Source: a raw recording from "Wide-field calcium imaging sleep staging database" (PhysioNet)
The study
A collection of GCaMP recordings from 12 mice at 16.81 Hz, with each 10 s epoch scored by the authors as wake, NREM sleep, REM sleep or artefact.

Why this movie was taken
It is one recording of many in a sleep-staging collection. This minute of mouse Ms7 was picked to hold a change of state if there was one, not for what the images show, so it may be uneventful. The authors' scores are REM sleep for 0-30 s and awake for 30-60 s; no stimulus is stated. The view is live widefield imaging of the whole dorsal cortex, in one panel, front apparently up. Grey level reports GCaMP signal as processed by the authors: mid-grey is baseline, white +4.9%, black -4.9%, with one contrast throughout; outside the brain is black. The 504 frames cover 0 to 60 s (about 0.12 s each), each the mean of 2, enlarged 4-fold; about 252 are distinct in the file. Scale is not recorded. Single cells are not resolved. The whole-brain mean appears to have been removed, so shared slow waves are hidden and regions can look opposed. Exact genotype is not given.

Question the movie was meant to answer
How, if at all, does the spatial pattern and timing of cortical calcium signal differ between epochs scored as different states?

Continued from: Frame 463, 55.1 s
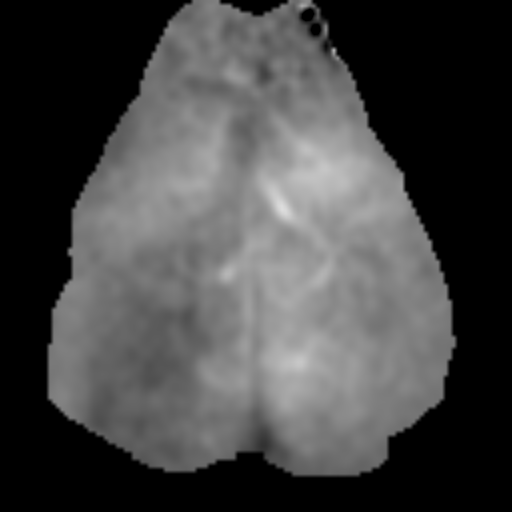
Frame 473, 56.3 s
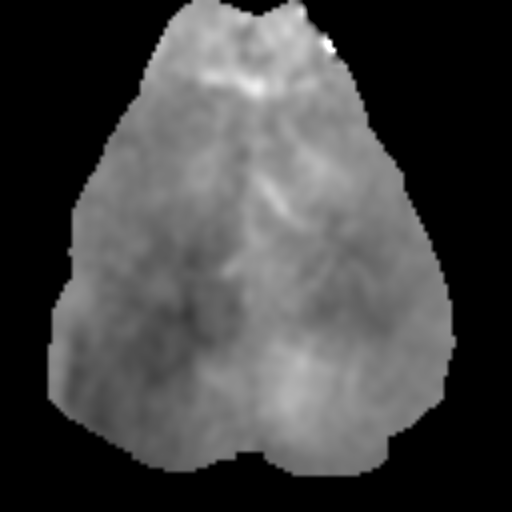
In scored wake, the frontal-motor and anterior somatosensory gain recedes while parietal and posterior somatosensory cortex disengage on both sides. The left anterior gain is largely gone by 55.9 s, and the right weakens more slowly. The left low zone deepens and reaches forward and medially, and a shallower right partner forms from about 56.0 s. Right visual-retrosplenial cortex broadens from its small core into a patch by 55.9 s and holds. This bilateral but unequal shift suggests shared thalamic or arousal-related drive, as a guess. Faint branching lines in the right dip leave room for a vascular share.

The seam along the rostral rhinal veins flips from dark to bright within about 0.2 s around 56.1 s, together with the olfactory bulb region ahead of it, so movement or blood is likelier than neuronal firing. The parietal fall starts earlier, though mean removal may deepen it.

Correction: the front-back opposition at 55.1 s faded within about a second, so it resembled early REM in place but not in persistence.

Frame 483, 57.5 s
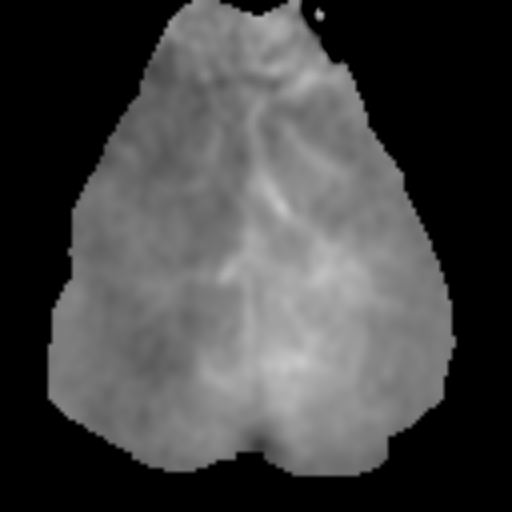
In scored wake, right parietal and posterior somatosensory cortex re-engage, and with visual-retrosplenial cortex they form one broad raised territory. The right dip shrinks from 56.5 s, is nearly gone by 57.1 s and gives way to a parietal gain by 57.3-57.5 s. The left low zone eases more slowly and stays below baseline, while left frontal-motor cortex slips lower from about 57.0 s. Recovery on both sides fits a shared thalamic or arousal-related drive, with stronger local recruitment on the right, as a guess. Mean removal may link the left frontal fall to the right gain, and the sharp midline border leaves room for movement or blood.

The seam along the rostral rhinal veins brightens further to 56.5 s, then fades by 57.1 s, before most of the parietal gain develops, so the two are not simply one event. The left lateral strip clears too, and a dark spot at the posterior midline, probably where sinuses meet, fluctuates. Fine lines near the midline stay in place, as vessels would.

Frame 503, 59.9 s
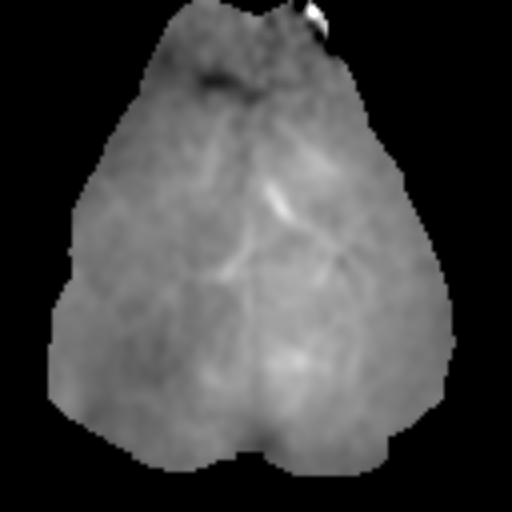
In the last seconds of scored wake, right parietal and posterior somatosensory cortex stay engaged, about 1.2% above the mean from 57.9 to 59.3 s, and weaken only in the last half second, while the visual-retrosplenial core behind them strengthens slightly by 59.5 s. Both frontal-motor territories gain relative to the brain mean: the left returns from its low towards baseline by 59.0-59.5 s, and a right patch is clearest at 59.5-59.9 s. Left parietal and lateral visual cortex stay low. A partial return to front-back balance on the left, through shared thalamic or arousal-related drive, is my guess, though mean removal links these shifts.

The left rostral rhinal vein darkens within 0.4 s, is deepest at 59.0 s and persists while the cortex behind it recovers, so blood or movement does not simply drive that recovery. The fixed bright lines follow the veins throughout.

Over the minute, posterior medial engagement and lateral somatosensory loss were more prominent after 30 s, but changing patterns and vascular disturbance within both states prevent one transition from defining a state signature.

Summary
Thalamic input, callosal links and neuromodulators shape which cortical territories are active together, and GCaMP reports the summed calcium in very many neurons, here relative to the brain mean. In scored REM, lateral frontal-motor and anterior somatosensory cortex led, 1-2% above the mean, while the low posterior areas changed over seconds (0-10 s). This opposition dissolved by 11.4 s, leaving a right parietal focus. A blood- or movement-related surge interrupted it at 21-25 s. From about 27 s, before the scored boundary, medial motor and parietal cortex rose as lateral cortex fell. After 30 s, lateral somatosensory cortex dipped on both sides (31-39 s, to about 3% below the mean, with a lull at 35.8 s), and visual-retrosplenial cortex rose, more on the right, staying near 3% until about 46 s. It then dropped to 2.4%, rebounded at 50-51 s and shrank again, while an anterior gain briefly returned near 55 s. Losses along the sagittal sinus and the rostral rhinal veins, in front of which the olfactory bulbs probably lie, recurred in both states.

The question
The movie answers it partly. Posterior medial gain with lateral somatosensory loss was more prominent in scored wake (32.4, 38.6 and 42.5 s) than in scored REM (0.0, 3.6 and 15.0 s), and lasted longer than most REM patterns. The direction is surprising. Other widefield work finds occipital and retrosplenial cortex high and sensorimotor cortex low in REM, with motor cortex most active in wake and REM-like maps returning in drowsiness (PMC9653484). Related posterior-high maps appear in REM in another mouse of this collection and, with lateral somatosensory loss, in an NREM epoch of Ms7; the strong posterior gain is missing from two other awakenings of Ms7. Reorganisation also began near 27 s, and anterior gain appeared in both states (3.6 and 55.1 s). With one transition, ten-second scores, vascular or movement disturbances in both states (21.9, 30.1 and 49.6 s) and the brain mean removed, neither a state signature nor any change in overall activity can be established.

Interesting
1. Right visual-retrosplenial cortex outlasts its left partner after 30 s and stays above the mean to the end. This could mean asymmetric visual or arousal-related drive, drowsiness rather than full waking, or uneven optics. Confidence: high for the pattern, low for the cause. Test: compare many awakenings in darkness, with pupil tracking, electrophysiological staging and haemodynamic correction.

2. Lateral somatosensory cortex falls on both sides at 31-34 s, with ring-like and branching texture, although facial movement in wake usually raises its calcium (PMC9653484). Vessels may mask neuronal activity, or neurons may rise less than the brain mean. Confidence: moderate for a vascular share. Test: reflectance imaging with whisker video, and GFP-control mice, keeping the mean.

3. Fixed lines brighten slowly from about 36 s to 44 s and persist to 59.9 s. They follow tributary veins of the sagittal sinus that darkened at 17-19 and 31.7 s. Waking from REM lowers cortical blood volume within seconds (PMC7758068), so the veins may hold less blood, yet the same veins darken around an NREM awakening in another Ms7 recording, and slight displacement could look similar. Confidence: high that they are vessels, low for the cause. Test: measure vessel diameter by two-photon imaging across both kinds of awakening, with motion correction.

